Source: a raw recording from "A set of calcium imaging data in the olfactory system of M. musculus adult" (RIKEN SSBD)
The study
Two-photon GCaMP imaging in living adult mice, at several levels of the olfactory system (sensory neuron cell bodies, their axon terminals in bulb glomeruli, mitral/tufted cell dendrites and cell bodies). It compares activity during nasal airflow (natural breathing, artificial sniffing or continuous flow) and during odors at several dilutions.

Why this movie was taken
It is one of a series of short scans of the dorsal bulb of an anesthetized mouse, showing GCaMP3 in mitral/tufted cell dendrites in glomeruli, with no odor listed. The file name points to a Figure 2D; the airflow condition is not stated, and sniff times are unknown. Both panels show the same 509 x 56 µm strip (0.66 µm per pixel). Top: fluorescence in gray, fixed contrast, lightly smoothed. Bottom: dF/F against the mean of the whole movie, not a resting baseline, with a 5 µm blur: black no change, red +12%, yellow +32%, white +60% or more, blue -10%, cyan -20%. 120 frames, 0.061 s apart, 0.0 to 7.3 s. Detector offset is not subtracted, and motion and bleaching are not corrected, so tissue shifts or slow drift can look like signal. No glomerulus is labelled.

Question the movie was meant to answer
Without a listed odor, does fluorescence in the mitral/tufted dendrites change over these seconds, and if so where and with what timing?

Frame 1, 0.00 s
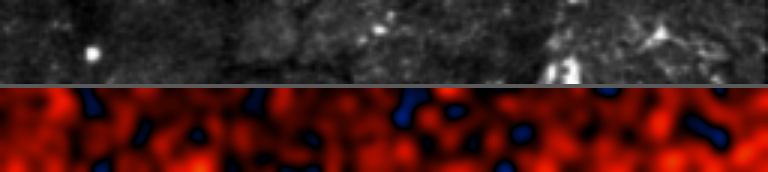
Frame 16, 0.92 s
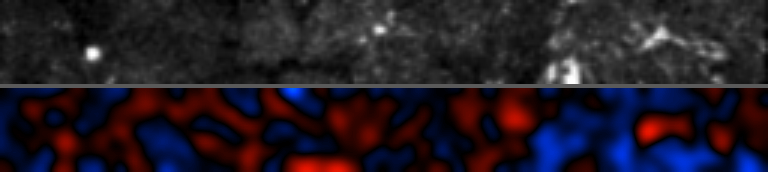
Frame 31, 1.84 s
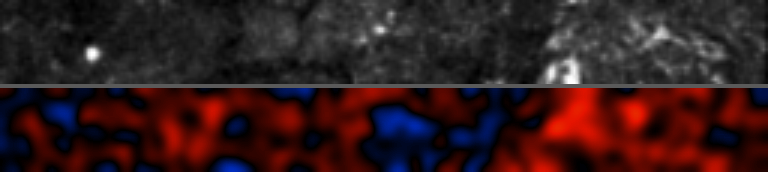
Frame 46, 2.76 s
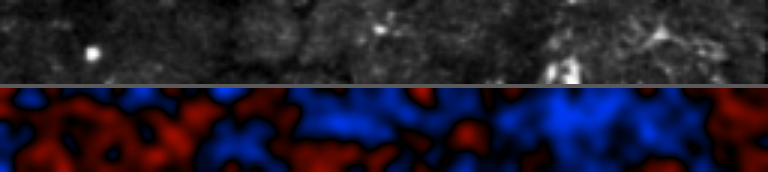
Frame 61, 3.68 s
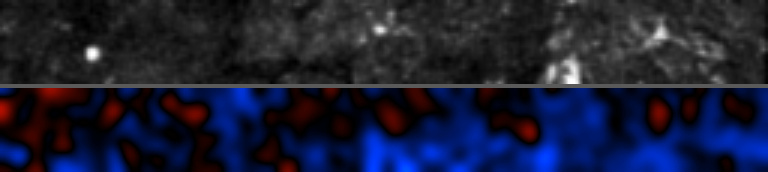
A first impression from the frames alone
A 2.9 per second rhythm in mitral/tufted neuropil without a listed odor, with a steady swing size. Seen in frames: this neuropil brightens and dims together for 21 cycles of about 0.345 s with little spread. The highs drift down from about 9% to 4-5% above the movie mean and the lows deepen from about -4% to -7%, yet the high-to-low swing stays near 11-13% (0.74 s and 6.63 s highs, for example). So the baseline drifts but the response shows no clear adaptation. Inference: airflow-paced sensory input that does not adapt over 7 s is one reading. The regularity may also mean artificial sniffing or fixed ventilation rather than free breathing. A heartbeat alias is unlikely: a signal near the frame rate minus 2.9 per second should place almost a full cycle of bands across the scanned lines of each frame, whereas these frames show at most one gradient.

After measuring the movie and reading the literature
Breathing-rate rhythm in smell-center dendrites without listed odor
In an anesthetized mouse with no odor listed, one patch of the olfactory bulb brightens and dims 2.9 times a second with no measurable loss of swing over 7 seconds, most likely because air moves through the nose at each breath, an effect that is already well known.

What is missing comes first: there is no breathing trace, no no-airflow control and no structural marker, so the link to airflow is inferred.

The rhythm itself is there. At the right end of the strip, about 145 um of process-rich tissue brightens and dims 21 times in 7.3 s, at 2.90 per second with a period spread of 3.4%. The swing averages 10.5% with no significant trend (-0.17 +/- 0.13% per second), whereas highs and lows drift downward. A fall of roughly 30% is still possible, and the rhythm was already running at frame 1, so this says little about adaptation. Mid-strip tissue follows at the same rate, more weakly and about 66 ms later, so the rhythm is not confined to one end.

It is a tissue signal. Movement at this rate exists but is about 0.1 um; image gradients explain 1.2% of the modulation against 65% for a change proportional to brightness. Inside the patch most neuropil varies by 9-10% in the gray panel and the bright cell by 1%, which a shared focus or gain change would not give; 11% of that cell's samples are clipped. Axial motion acting only on fine processes remains possible. Line timing excludes a faster, aliased rhythm if lines run from top to bottom: phase advances 0.145 cycle, against 0.178 predicted for a true rate and -0.82 for the alias.

The same band is strong in 3 of 4 movies and weak in the fourth. In movie 30 one patch leads by 77 ms. Rates differ between movies, and in 3 of 3 strong movies phase wanders more than a strictly periodic signal with white noise would. That leans toward natural breathing; an earlier version of the test was inconclusive.

The best explanation is nasal airflow driving the mitral/tufted dendrites at each breath. Mechanical sensing and faint ambient odor cannot be separated. The rate depends on the stated 0.061 s frame interval; at the 28 Hz that the record gives for most strips it would be about 5 per second.

This is known biology. PMC7378796, the nearest paper opened, reports breathing-locked calcium signals without odor in anesthetized mice and 2-4 per second breathing. PMC3610170 reports odor-free modulation of mitral/tufted populations. PMC6597857 found clean-air responses rare in cell bodies. The source paper, probably Iwata et al. 2017, could not be opened; PMC7378796 credits it with sniff-locked population signals. Nothing new is left beyond another example.

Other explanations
1. Artificial sniffing or fixed ventilation: about 0.15 within the airflow explanation. For: CV 3.4%. Against: rate differs among movies and phase wander is above strict periodicity in 3 of 3; the white-noise assumption limits that test.
2. Breathing movement without calcium: about 0.06. Motion exists, but explains 1.2% of the pattern, and the bright cell inside the patch barely varies (1.0% against about 9-10%; 11% of its samples clipped, so its value is a lower bound). Axial motion acting only on fine processes is not fully excluded.
3. Heartbeat or blood volume at the true rate: about 0.04. Slow for a mouse heart (established knowledge). If frames came at the record's 'about 28 Hz' instead of the stated 0.061 s, the rate would be about 5 per s and this rival would gain weight.
4. Aliased faster rhythm: below 0.02, excluded by line phase if lines run top to bottom.
5. Intrinsic bulb rhythm independent of breathing: about 0.03, untestable here.

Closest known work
Nearest: PMC7378796 (passages opened): two-photon GCaMP6f in sensory neuron terminals and mitral/tufted cells of anesthetized mice without odor; robust locking to a 2-4 per s breathing rhythm with recorded airflow. Same: preparation, rate band, no odor, calcium signal. Differs: GCaMP6f, cell bodies for mitral/tufted cells, airflow recorded. Left as new here: nothing beyond a GCaMP3 dendrite example without airflow trace.
PMC3610170 (passages opened): mitral/tufted GCaMP2, anesthetized and awake; population activity modulated by breathing even without odor, judged not hemodynamic. Differs: slower anesthetized breathing (about 0.8 per s), largely wide-field.
PMC6597857 (passages opened): clean-air responses in only 9.5% of superficial tufted and 0% of mitral cell bodies under slow artificial inhalation; a partly contrary result.
PMC8059884 (passages opened): inhalation-linked glutamate input to mitral/tufted dendrites, mostly with odor.
Not opened: PMC2227320 (mechanical sensing by olfactory neurons, not in the collection) and Iwata et al. 2017.

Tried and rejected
Alias: rejected by line phase. Lateral motion: rejected as main cause, 1.2% of the pattern. Shared focus, laser or gain change: rejected by the weakly varying bright cell. Repeated frames: none. First periodicity simulation: inconclusive, wander just above its 99th percentile (0.0270 vs 0.0264) but CV below its 5th percentile, because its noise included leftover rhythm; redone with out-of-band noise. Swing decline: not significant. A patch in movie 30 (142 +/- 21 ms) had coherence 0.64, below the 95% null of 0.67, and was dropped; movie 75's second patch (0.79) is near the 99% null of 0.78.
Could processing produce it? Movie-mean dF/F and blur cannot create a 2.9 per s rhythm, and the gray panel shows it too. The movie mean sets where zero lies, so 'highs' and 'lows' are relative. The 5 um blur spreads the signal locally, and the uncorrected offset makes swing sizes lower bounds.

